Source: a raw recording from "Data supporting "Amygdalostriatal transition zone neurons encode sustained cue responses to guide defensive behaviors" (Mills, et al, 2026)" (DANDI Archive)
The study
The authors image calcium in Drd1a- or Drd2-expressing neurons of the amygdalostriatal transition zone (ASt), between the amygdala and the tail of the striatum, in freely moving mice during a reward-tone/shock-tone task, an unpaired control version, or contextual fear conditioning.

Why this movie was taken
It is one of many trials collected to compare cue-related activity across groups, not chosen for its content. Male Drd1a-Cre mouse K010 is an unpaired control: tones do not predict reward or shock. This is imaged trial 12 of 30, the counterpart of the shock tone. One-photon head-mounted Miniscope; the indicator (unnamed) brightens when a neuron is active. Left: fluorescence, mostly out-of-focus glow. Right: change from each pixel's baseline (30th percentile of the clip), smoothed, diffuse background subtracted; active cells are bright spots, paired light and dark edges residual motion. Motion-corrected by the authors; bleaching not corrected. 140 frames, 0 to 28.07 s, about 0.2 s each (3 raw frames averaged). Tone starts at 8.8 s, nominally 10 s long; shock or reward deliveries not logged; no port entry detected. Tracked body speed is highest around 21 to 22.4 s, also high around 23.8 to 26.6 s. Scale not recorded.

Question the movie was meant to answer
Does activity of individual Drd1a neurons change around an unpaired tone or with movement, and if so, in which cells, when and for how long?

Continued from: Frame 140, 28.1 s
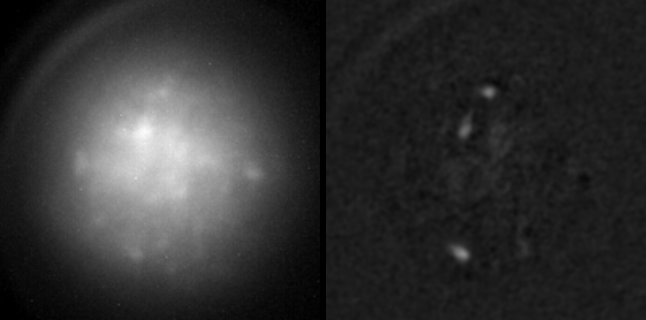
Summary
Drd1a neurons of the ASt are probably mainly striatal-type GABAergic projection cells, which elsewhere stay silent until convergent excitation depolarises them. Spiking admits calcium, and the indicator brightens. Here they fired sparse, staggered bursts, rising over about 0.2 to 1.2 s and losing half their signal in about 0.4 to 2.6 s.

Two cells were already active at the start. Before the tone, bursts began in succession: the first burster (0.6 s), an inner flank cell (2.0 s), a lower-margin cell (2.4 s), an outer flank cell (2.8 s), a cell below centre (3.6 s), an upper cell (4.8 s), the flank cell again (6.3 s) and an upper neighbour (about 7 s). During the tone, the inner flank cell recurred (9.5, 13.5 and 16.2 s), a lower cell fired at 10.1 s, an opposite-margin source at 13.5 s, and two more flank sources at 16.2 and about 17.5 s. Around the fast movements, a central cell (by 21.8 s), an upper-margin cell (22.6 s) and others fired in turn. By position, five of these late bursts are repeats: the 4.8 s upper cell (22.6 s), the cell active near 19 s (23.2 s), the first burster (24.0 s), the 10.1 s lower cell (25.6 s) and the lower cell active at the start (26.3 s). By 28.1 s, calcium was only being cleared.

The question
Partly answered. Individual cells change activity clearly, but I see no recruitment locked to tone or movement. About ten onsets fall in the 8.8 s before the tone, ten during its 10 s and eight in the 9.3 s after it. The frame at 4.8 s shows several cells active four seconds before the tone. At 9.1 s no new cell has responded; the first onset in the tone is the flank cell's, 0.7 to 0.9 s in, and the next comes at about 1.3 s (10.1 to 10.3 s). The 16.6 s frame shows only a late, local flank event. The mouse moved fast (mean speed above 200 camera pixels per second) at 9.8 to 11.2, 21.0 to 22.4 and 23.8 to 26.6 s, a fifth of the clip, and about a fifth of onsets fall there. The largest burst, 22.6 to 23.6 s, falls between two fast periods. The best candidate for a movement link is the lower cell, whose two bursts (10.1 and 25.6 s) both came in fast periods, but two events prove little. In another recording of this mouse without tones, cells also burst in a scattered, recurring way. One trial, with clipped peaks, coarse speed values and small residual motion, cannot exclude weak modulation; repeated trials and extracted traces are needed.

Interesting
First, the inner flank neuron fired five times, 2.7 to 4.3 s apart, until 16 s and not afterwards. This could mean slow fluctuations in its input or excitability, and perhaps loss of that input as movement increased. I am confident of recurrence, much less of rhythm. Interval statistics across all trials, against shuffled onsets, would test it.

Second, the outer flank source fired with the inner cell at 16.2 s, nearly a second after it at 2.8 s, and not at all during the inner cell's other three bursts; an overlapping neighbour then rose alone by 17.6 s. That excludes scattered light as the link and suggests input shared only at times. Confidence is moderate. Source-separated traces or two-photon imaging would tell.

Third, two upper neurons burst in opposite order: the first burster before the upper cell early on, and after it at 22.6 to 24 s. That argues against a fixed chain and for independent or changing inputs. In dorsal striatum too, distinct subsets of cells are engaged moment by moment and individual cells respond unreliably [PMC11057506]. Confidence is high for cell identity and low for the interpretation. Cell registration and pairwise lag distributions over the 30 trials would test it.

